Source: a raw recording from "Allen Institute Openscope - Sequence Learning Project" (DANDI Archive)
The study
Head-fixed mice passively watch three 2 s natural movie clips (A, B, C) while two-photon microscopy images four visual cortical areas at two depths each, before, during and after training on the fixed sequence A-B-C. It asks whether cortical neurons come to predict a learned sequence, and whether this is common to several areas.

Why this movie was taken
It is one excerpt of many recordings, not chosen for what it shows. Awake female mouse 686385 (158 days, Cux2-CreERT2;Camk2a-tTA;Ai93), lateromedial visual cortex (LM), 175 µm deep, 69 min into a training session, in the random-order part after 500 A-B-C repeats. GCaMP6f in upper-layer excitatory neurons brightens when a cell fires. Left: fluorescence. Right: same field as dF/F against each pixel's median in this clip, 0% (black) to +34% (white); flickering speckle is noise. Onsets (s): C -1.2, A 0.8, C 2.8, grey 4.8, B 6.8, C 8.8, C 10.8, B 12.8, C 14.8, C 16.8, grey 18.8, B 20.8, B 22.8, A 24.8, C 26.8, B 28.8, A 30.8, B 32.8, C 34.8, B 36.8, A 38.8, A 40.8, A 42.8, B 44.8, A 46.8, B 48.8, A 50.8, A 52.8, A 54.8, B 56.9, B 58.9. Running speed 0 throughout. 142 frames, about 0.42 s apart, 4 raw frames averaged each; motion-corrected, cropped, smoothed. Pixels 1.1 µm.

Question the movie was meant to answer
Which cells, if any, change in fluorescence, when, and is there any relation to the clips or grey screen?

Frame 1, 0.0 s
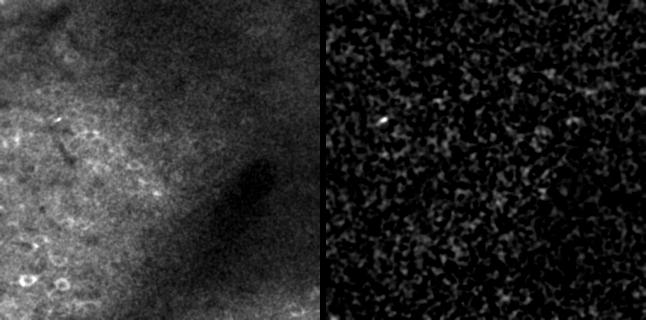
These are layer 2/3 excitatory neurons of area LM, a higher visual area that receives input from V1, in an awake mouse sitting still. When a neuron fires, calcium enters through voltage-gated channels and binds GCaMP6f, so its fluorescence rises quickly and falls over several hundred milliseconds. Many somata appear as rings because the sensor fills the cytoplasm but is largely excluded from the nucleus. The haze between them is neuropil, the mesh of labelled dendrites and axons. Blood vessels carry no sensor and absorb light, which probably explains the broad dark band and the thinner dark streak.

After 500 A-B-C repeats, the clips now come in random order, testing whether cells follow the image itself or what training led them to expect.

Clip C has been on for 1.2 s, and the population is mostly quiet: the brightest ringed somata barely stand out in dF/F, so their brightness is near their usual level, reflecting high resting calcium or expression. One small, elongated structure beside the thin vessel is clearly above its median. It is smaller than the ringed somata and has no dark nucleus, so it is probably a dendrite segment or the edge of a cell. One frame cannot link it to C.

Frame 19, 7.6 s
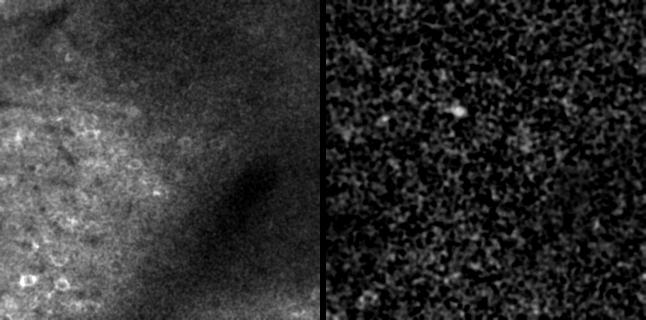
LM is coding sparsely, yet one neuron fires powerfully as clip B begins. Single neurons fire one after another while most stay near baseline. In clip A, a soma beyond the thin vessel is active 0.5 to 0.9 s after onset, and a ringed soma near the broad vessel brightens by about 60% at 1.7 s and is back at baseline within a second. At 3.4 s, 0.6 s into C, a cell at the field's edge doubles its fluorescence and a small soma past the end of the broad vessel rises with it. That small soma fires again just after grey begins, so it is not exclusive to C. A different cell is active 1.5 s into grey, so firing continues without a clip.

At 7.1 s, 0.3 s into B, a soma beside the two brightest ringed somata rises by about 86% and its thick process fills with calcium, as back-propagating spikes would do. Its signal has mostly cleared by 7.6 s, when another compact cell is bright and a faint, diffuse neuropil rise of about 4% may reflect shared input. The small structure first seen during C is weakly active again, so it is not exclusive to C. These brief transients fit short spike bursts; whether any follows its clip needs repeats.

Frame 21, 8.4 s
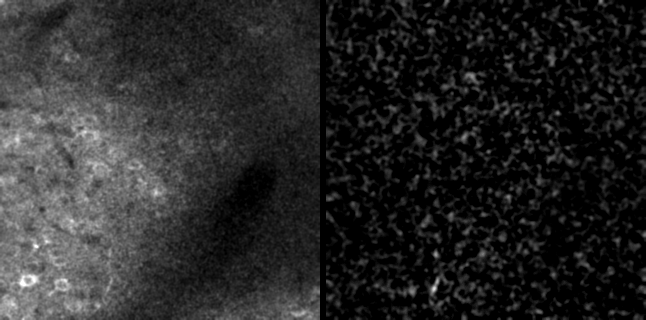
The compact cell that fired early in clip B falls almost silent within one frame. Its signal drops from about 38% to 11% above median by 8.0 s and is gone by 8.4 s, about as fast as GCaMP6f can decay after a short spike burst, so B does not hold it active for the whole clip. The shared neuropil signal also drops by 8.4 s, which may mean less summed input to these neurons.

At 8.4 s, 1.6 s into B, a thin, thread-like process beyond the two brightest ringed somata rises above its median for a single frame, and it is also visible as a fine line in the raw fluorescence. Its shape suggests a dendrite, perhaps filled with calcium by back-propagating spikes or local synaptic input. The surrounding rings and the thin vessel show no clear change, so a calcium signal is more likely than a shift of the imaged plane. No soma clearly activates with it, so its parent cell and any link to B remain unknown.

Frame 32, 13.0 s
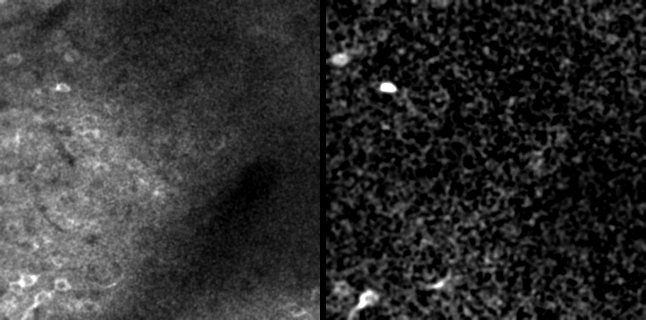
A neuron that fired as the first B clip began fires again as the second begins, inside a broader event that started before B. The soma past the end of the broad vessel is bright 0.4 s into the first C, as it was 0.6 s into the previous one, but barely rises after C restarts, so it responds unreliably at best. A small soma below the thin vessel is active at 10.1 and 10.5 s, then LM is nearly quiet through most of the second C.

At 12.6 s, still in C, the neuropil has already risen by about 8% and a curved process and a cell near the broad vessel are brightening, so B cannot have started this event. At 13.0 s, 0.2 s into B, the curved process peaks and three somata are bright, one with a thick process. That third soma, which fired 0.3 s into the previous B, rises by about 47% after staying silent through grey and both C clips. Visual input can reach LM this quickly through V1, so a feature in B's first frames may drive it. Surrounding rings and vessels keep their places and contrast, which argues for real firing, though two repeats are few.

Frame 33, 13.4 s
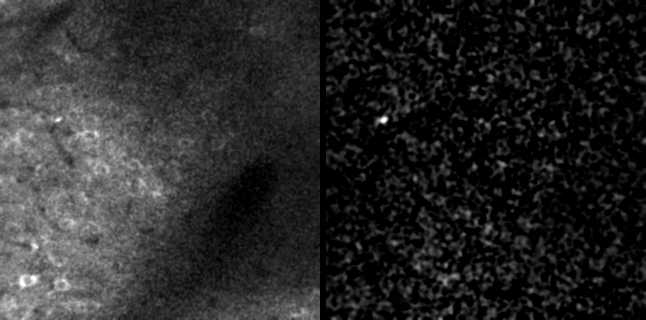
The joint activity around B's onset ends within one frame, as short spike bursts should. By 13.4 s, 0.6 s into B, the soma with the thick process has fallen from about 47% to 7% above median, and the other two somata and the curved process are also close to baseline. The same soma lost its signal just as quickly after the first B onset, so its firing belongs to the clip's opening moments and is not sustained by B. Its process and the curved process sink back into the haze because, at resting calcium, thin neurites are little brighter than the surrounding neuropil. The thin vessel and the fine dark, vessel-like line nearby keep their contrast, so the tissue has not visibly left the plane of focus.

One compact structure at the end of the thin vessel now brightens alone. It is probably the one active during C and earlier in B, perhaps a dendrite segment, and it shows no clear clip preference. Otherwise LM returns to sparse activity while B continues.

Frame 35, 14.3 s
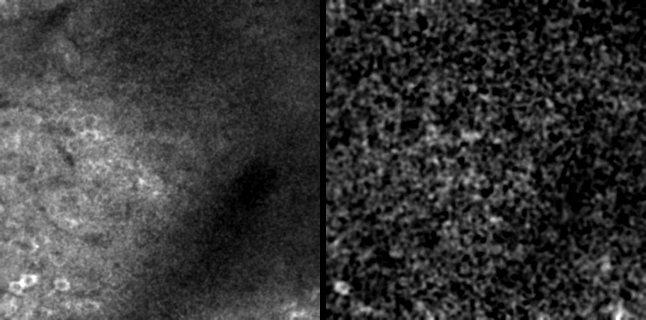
Late in clip B, firing passes to other LM neurons and then a broad neuropil rise follows. The compact structure is silent by 13.9 s, when two cells are bright 1.1 s into B: one beside the thin vessel and a ringed soma touching the brightest pair. The first is back in the background by 14.3 s, so it probably fired only a short burst. The ringed soma, which had also risen briefly at 13.0 s, stays about 30% above median around its dark nucleus across both frames, suggesting longer or repeated firing, since its neighbours do not brighten with it.

By 14.3 s the neuropil is about 9% above its mean, the highest of the movie so far, and the rise is far smaller over the broad vessel, as expected if many labelled dendrites and axons carry more calcium. A structure at the field's far corner also strengthens. The thin vessel and the rings do not blur, so movement is an unlikely cause. Shared synaptic input or a change in arousal could cause it. The rise peaks 1.5 s into B, which does not fit a simple onset response.

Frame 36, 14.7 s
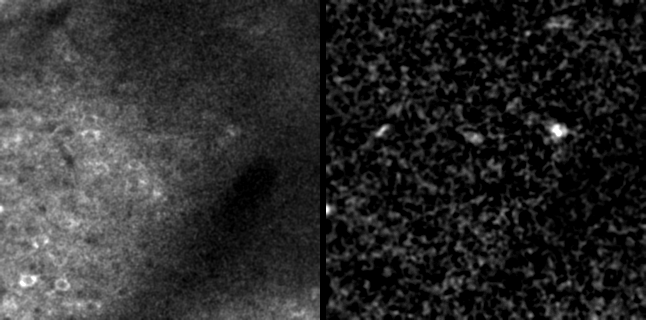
LM returns to sparse firing at the end of clip B as the shared signal fades and a few separate cells take over. By 14.7 s the neuropil has fallen from about 9% to 3% above its mean while the vessels look the same, so the drop probably reflects less shared input and calcium clearance. The ringed soma touching the brightest pair has also lost nearly all its signal, which fits the end of its burst.

A compact cell near one end of the broad vessel now rises by about 77%, so it probably fired a spike burst. A small structure near the thin vessel, another at the field's edge and a weaker cell between the two vessels also rise.

This is 1.9 s into B, just before C, so a visual response to C is unlikely. C followed B in training, so anticipation is conceivable. However, the same compact cell also rose late in the preceding C, at 12.6 s, before B, so its firing does not point specifically to an expected C; late clip drive or spontaneous firing fits equally well.

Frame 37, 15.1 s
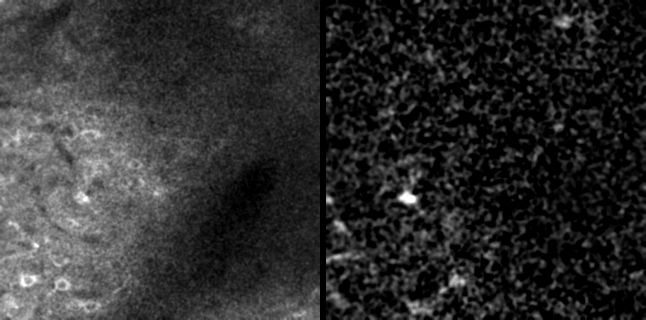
A soma below the thin vessel fires as B gives way to C, but its history argues against a response to C's opening frames. By 15.1 s, 0.3 s into C, it has risen by about 46% and is one of the brightest objects, with a short process rising from it. The same soma was active more weakly at 10.1 and 10.5 s, late in an earlier C, and stayed silent as the two earlier C clips began. Fine curved and straight processes brighten in the same frame as the neuropil climbs again to about 6% above its mean. They are probably dendrites or axons sharing in this raised activity; one curved process runs near the one seen at 13.0 s but further out. Vessels and static rings keep their contrast, so a change of imaged depth is not needed to explain them.

The compact cell near the broad vessel is almost back to baseline as its calcium clears. Its signal does not continue into C, so anticipation of C gains no support. A weak patch near the field's far edge is also above median.

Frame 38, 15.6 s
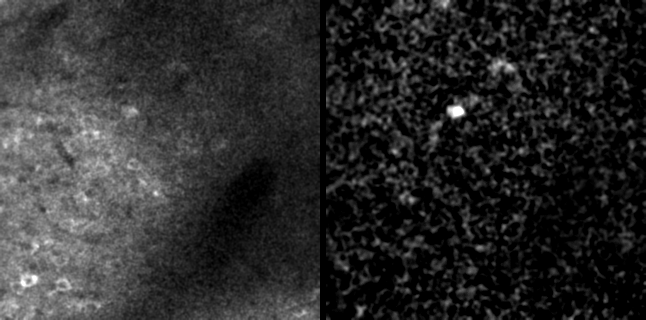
LM firing moves on within clip C: the soma below the thin vessel falls silent and a different cell takes over 0.8 s into the clip. The first soma drops from about 46% to 15% above median, and its process, the curved process and other fine neurites sink back together as the neuropil signal falls. Calcium clearance explains this fall, since the vessels and resting rings show no matching change.

A compact cell beyond the thin vessel, away from the brightest ringed somata, rises by about 67% and is also visible in raw fluorescence. Because it brightens far more than its surroundings, it probably fired a short spike burst. It is the same cell that fired 0.8 s into B at 7.6 s, so it is not exclusive to C. A weaker, arc-shaped patch farther out may be the rim of another active soma. The timing allows a response to a feature within C, but spontaneous firing fits too. Another C starts at 16.8 s, so repetition can be tested soon.

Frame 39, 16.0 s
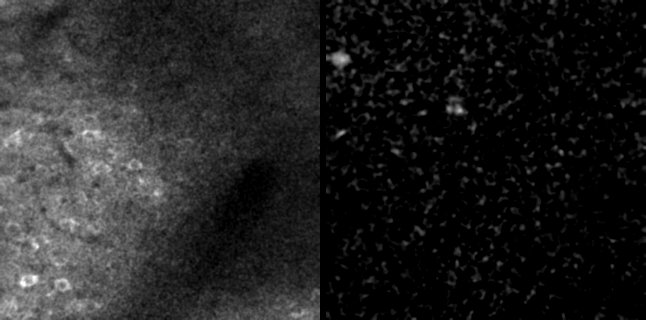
Firing passes from one LM neuron to another in the second half of clip C, while the shared background falls. The compact cell beyond the thin vessel drops from about 67% to 20% above median, leaving a weak, patchy remnant. This fits calcium clearing after a short burst, so C does not keep the cell firing.

A different soma, at the edge of the field, rises by about 33% 1.2 s into C and appears as a soft patch in raw fluorescence, so it probably fired. It was also one of the somata active at 13.0 s, just after B began, so it is not exclusive to C. A small elongated structure nearby along the edge also rises, perhaps a neurite or the rim of another cell. The arc-shaped patch has faded.

The neuropil falls to about 3% below its mean, ending the stretch of raised activity that began at 12.6 s, which suggests less shared input. With less haze around them, some faint rings stand out better. Neither cell can be called selective for C.

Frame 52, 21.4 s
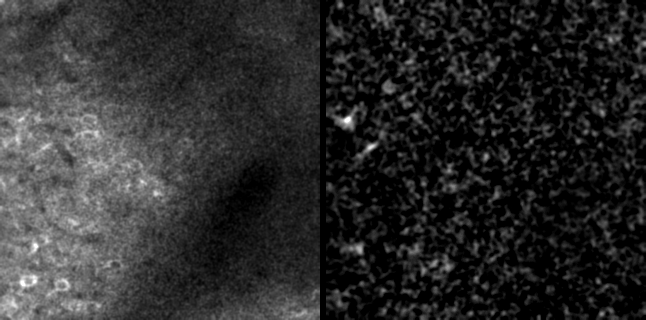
Two LM neurons that fired together early in clip C at 3.4 s fire together again at 17.2 s, 0.4 s into a later C. One, at the field's edge, rises by about 53% and has been active only in C; the other, past the end of the broad vessel, has also fired in grey. At least two more cells are bright in the same frame, one of them already active at 16.8 s. The edge cell stayed close to baseline as three intervening C clips began, so any drive by C is unreliable. The cell active 0.8 s into the previous C stays silent, which argues against a fixed response in that neuron. The population is nearly silent at 18.5 s.

Grey then brings two of the strongest bursts so far. A large soma at the field's corner rises by about 80% at 19.3 s, 0.5 s into grey, and a soma beside the thin vessel with a tapering process rises by about 87% at 19.8 s. Both are dark by 20.6 s. A clip is therefore not needed for strong firing; clip removal or spontaneous activity could drive it.

At 21.4 s, 0.6 s into B, a small soma-like patch and a neurite brighten as the neuropil rises by about 4%, which may be shared input.

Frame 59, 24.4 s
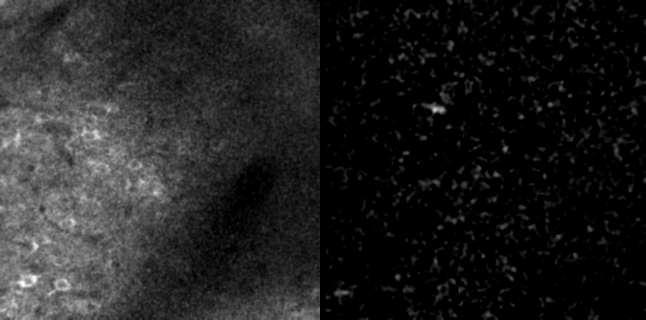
LM keeps firing through single cells, and repeating B does not reproduce the same activity. The soma-like patch and neurite from 21.4 s fade over the next two frames, while the diffuse neuropil rise peaks at 21.9 s and is still present at 22.7 s, so shared input probably contributes. A ringed soma rises by about 41% at 21.9 s, 1.1 s into the first B, and is still active around its dark nucleus at 22.3 s, suggesting a longer burst. At 22.7 s, just before B restarts, a soma at the field's corner fires strongly, and is dark by 23.1 s.

The second B opens with one strong burst: at 23.1 s, 0.3 s in, a cell between the sensor-rich tissue and the broad vessel rises by about 81%, then is silent by 23.5 s. It did not fire as earlier B clips began. The soma with the thick process, active at the first two B onsets, is silent at both of these, so its drive by B is at best unreliable or adapts. The ringed soma from 21.9 s also fails to repeat. The population is then nearly silent; at 24.4 s a small elongated structure beside that soma's position brightens, probably a neurite or the edge of a different cell.

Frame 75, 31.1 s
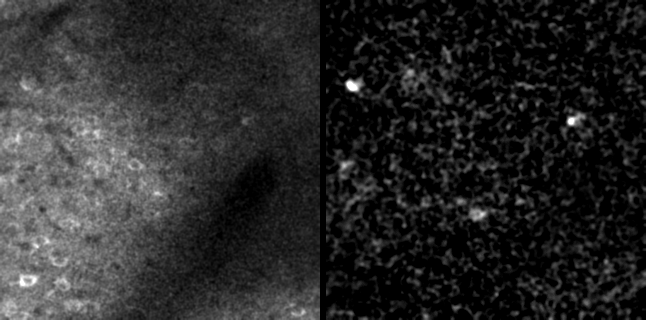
The field-edge neuron fires early in clip C for a third time, now with three other cells. LM is almost silent late in clip A after one cell at 25.2 s. At 27.3 s, 0.5 s into C, the edge cell rises by about 84% and the soma past the end of the broad vessel by 162%, with a cell near the opposite edge and one beside the brightest ringed pair. The edge cell is at baseline by 27.7 s, while the others clear by 28.6 s. The neuropil stays low, so these are separate spike bursts. The edge cell has now fired in three of six C onsets and in no other clip.

The soma past the broad vessel fires again 0.6 s into B, stays above median through that clip and rises once more at 31.1 s, 0.3 s into A, with the opposite-edge cell. The cell beside the pair fires 1.5 s into B. These repeats span different clips, so in these cells they suggest excitability or shared input rather than preference for one clip. As B began, the soma with the thick process showed only a weak rise of about 15%.

Neuropil also rises by 31.1 s, without a matching change in the rings of the brightest pair.

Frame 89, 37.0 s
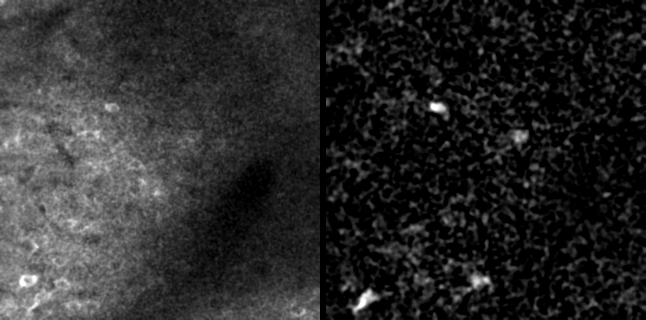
The random order replays the trained sequence A-B-C, and LM responds after C begins rather than before it. The cells active at 31.1 s are dark by 31.9 s, and through the rest of A and all of B no soma fires strongly; a tiny spot at 33.6 s and a thin process at 34.0 s are the main changes. At 35.3 s, 0.5 s into C, the field-edge cell doubles its fluorescence, together with a neighbour, and both are nearly dark in the next frame. This is its fourth burst in seven C onsets, each 0.4 to 0.6 s in, with none in other clips. That is the clearest sign yet of a neuron driven by one clip's content. Its absence at the end of B gives no support to anticipation of C.

At 36.6 s, late in C, a compact soma beyond the thin vessel and, weakly, the brightest ringed soma begin to fire. At 37.0 s, 0.2 s into the next B, the compact soma is still bright, and the soma with the thick process rises by about 41%, its third clear burst within 0.3 s of a B onset, out of seven. Another patch rises by about 56%. The paired rings do not dim, so tissue movement is not needed to explain the event.

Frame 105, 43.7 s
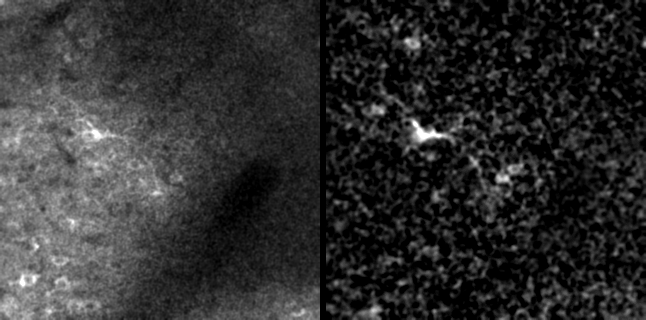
LM neurons fire sparsely as B gives way to three A clips in a row, and one soma repeats across them. By 38.2 s nearly all the signals from 37.0 s have decayed. A few spots at the field's edges are bright 0.3 s into the first A. At 39.5 s, 0.7 s in, the soma beyond the thin vessel rises by about 57%. It fired 0.5 to 0.9 s into the opening A at 1.3 to 1.7 s, and rises again weakly 0.8 s into the second A and moderately 0.5 to 0.9 s into the third. It stayed quiet in the A clips at 24.8 and 30.8 s, so a response to A is possible but unreliable. Other compact cells fire 1.5 s into the first A and 0.8 and 1.2 s into the second, each bright for about two frames.

At 43.7 s, 0.9 s into the third A, a bright body near the thin vessel has thick processes, probably dendrites filled by back-propagating spikes, and a finer process extends toward the broad vessel. Neuropil rises modestly. The paired ring keeps its brightness, so this neuron's strong signal suggests real firing, although a slight change of plane could help reveal such thin branches.

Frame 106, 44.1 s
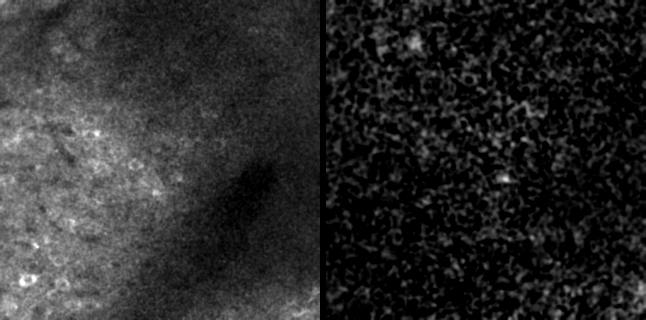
The branched neuron's signal ends within one frame, while two other LM cells stay active 1.3 s into the third A. By 44.1 s its body has fallen from about 33% to 8% above median and its dendrites are lost in the background, leaving only a compact spot in raw fluorescence. GCaMP6f can clear this quickly after a short burst, especially from thin dendrites, where calcium is removed fast. The finer process toward the broad vessel vanishes in the same frame, so it may belong to the same neuron. The paired ring does not change in brightness and the vessels keep their contrast, so refocusing is possible but not needed.

A compact cell near the end of the broad vessel and a soft patch toward the field's edge outlast the branched neuron, though the compact cell is dimmer. Their persistence suggests a decaying burst and longer firing. The compact cell also fired strongly 0.3 s into B at 23.1 s, so it is not tied to A.

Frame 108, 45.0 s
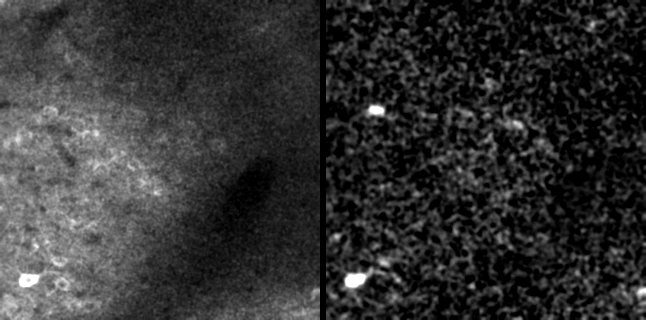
LM's firing passes to other cells as A gives way to B, and one of the two brightest ringed somata fires its strongest burst yet. By 44.6 s, 1.8 s into A, the compact cell near the broad vessel has nearly cleared. A soma at the field's corner, already raised at 44.1 s, more than doubles its fluorescence, and the ringed soma near the broad vessel rises by about 47%. That ringed soma fired at almost the same phase of A at 2.5 s, but not in the four A clips in between, so this is only a hint of a late-A response.

At 45.0 s, 0.2 s into B, the brightest soma saturates dF/F and its cytoplasm fills in around a small dark nucleus, after weaker bursts at 4.2, 21.9 and 36.6 s. The ringed soma beyond the thin vessel, which had been firing during A, rises by about 52%, and a ring beside the pair also brightens. The corner cell is fading. Neuropil is about 6% above its mean, so shared input may help recruit them.

The brightest soma stayed near baseline at this phase of B at 7.1, 13.0 and 37.0 s, which argues against a fixed onset response. The soma with the thick process does not fire this time.

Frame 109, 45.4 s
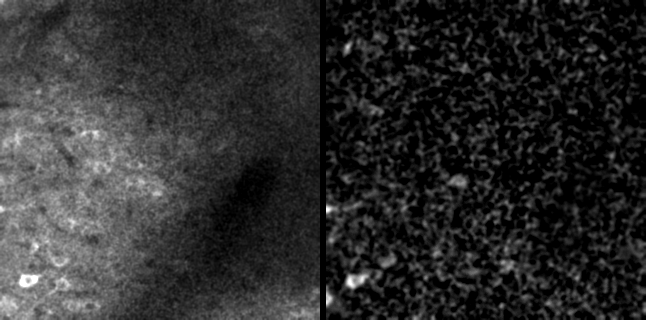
The strongly active ringed soma of the brightest pair is now clearing calcium as LM returns toward sparse firing 0.6 s into B. It no longer saturates dF/F as a whole, and its cytoplasm thins back around a wider dark nucleus, yet it stays well above its median, falling from about 27% to 19% above it. That gradual decline supports a real, fairly large burst at 45.0 s.

The ringed soma beyond the thin vessel falls faster, from about 52% to 15%, leaving only a weak dF/F trace, as expected after a shorter burst. The ring beside the pair is also decaying slowly. The neuropil signal falls a little while the thin vessel keeps its contrast, so these declines need no change of imaged plane.

Two compact structures at the field's edge brighten by about a third, probably cut-off somata or neurites, along with softer patches between the vessels. None of them was active 0.6 s into the earlier B clips, so they do not establish a response to B.

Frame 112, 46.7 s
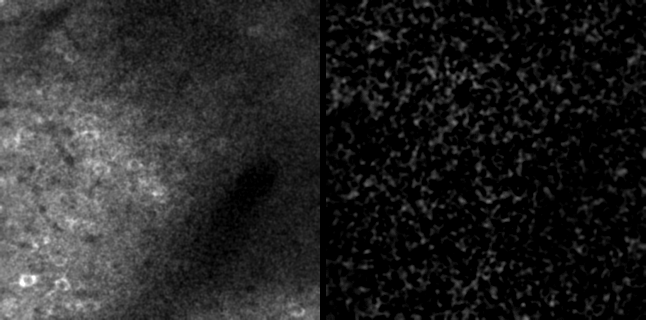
LM falls almost silent over the rest of clip B as the last bursts clear. The strongly active soma of the brightest pair is about 7% above its median by 45.8 s, about 0.8 s after saturating, and fully back by 46.7 s, which fits GCaMP6f decay after a real burst. Its ring remains bright in raw fluorescence, reflecting a high baseline rather than continued firing. The soft patches and one of the two edge structures also end by 45.8 s. The other edge structure, near the corner, holds its signal at about 30% to 46.2 s and then stops, so it probably kept firing rather than simply clearing calcium.

By 46.7 s, 1.9 s into B, no soma stands out and dF/F is low across the neuropil, suggesting little shared input.

At this same phase of the earlier B, at 14.7 s, a cell near the broad vessel was strongly active. Its silence now argues against fixed late-B drive or a fixed expectation of C.

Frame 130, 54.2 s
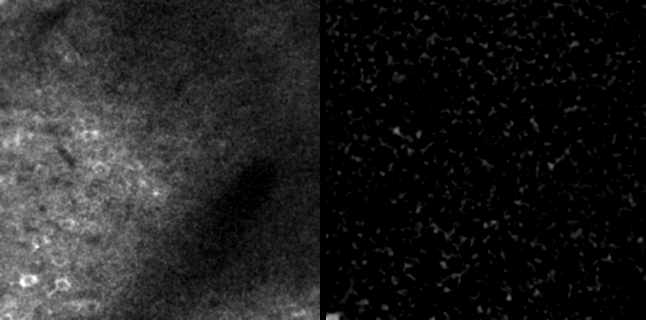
LM keeps firing a few cells at a time as A, B and two more A clips play, and both somata of the brightest pair take part. The cell between the sensor-rich tissue and the broad vessel rises by about 53% 1.1 s into A; it fired 0.3 s into B at 23.1 s. A separate soma follows 0.4 s into the next B, then the pair's dimmer ring is active at 49.6 and 50.0 s with a weaker rise in its brighter neighbour, and another soma rises by about 95% 1.6 s into B. The soma with the thick process stays silent at this B onset.

The brightest soma then fires across 51.3 and 51.7 s, 0.5 to 0.9 s into A, and its dark nucleus almost disappears, while its neighbouring ring stays at baseline. It also fired 0.2 s into B at 45.0 s, yet stayed quiet 0.9 s into A at 43.7 s, so it seems excitable across clips, not locked to A.

At 52.5 s, 1.7 s into A, the ringed soma near the broad vessel rises by about 34%, its third burst at this phase of A, though most A clips pass without one. By 54.2 s, neuropil is low and only a structure cut off at the field's corner is clearly active.

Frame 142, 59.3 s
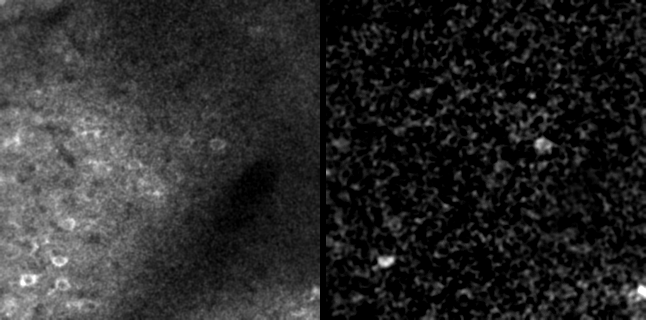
LM keeps passing brief firing between cells, and the ring beside the brightest pair produces one of the clearest bursts. It rises by about 74% 0.3 s into A, with its cytoplasm bright on one side of the dark nucleus, while the pair itself barely changes. It is dark by 55.9 s, when a compact cell nearer the broad vessel fires, peaking at 56.3 s; by 56.7 s both are silent. At 57.2 s, 0.3 s into B, a patch that also rose just after B began at 37.0 s brightens again. A ringed corner soma peaks 0.7 s into B, and several more cells fire around 58.0 s, one in the dim tissue lasting to 1.5 s.

At 59.3 s, 0.4 s into the second B, the ring beside the pair fires again, with an edge structure and the ringed soma near the broad vessel. The first fires after both A and B onsets and the last has now fired outside late A, so neither is exclusive to one clip.

Across the minute, one relation stands out. The field-edge cell fired in four of seven C onsets and in no A, B or grey. The soma with the thick process fired clearly at three of eleven B onsets and never elsewhere, a weaker case. Most other repeating cells crossed clips.

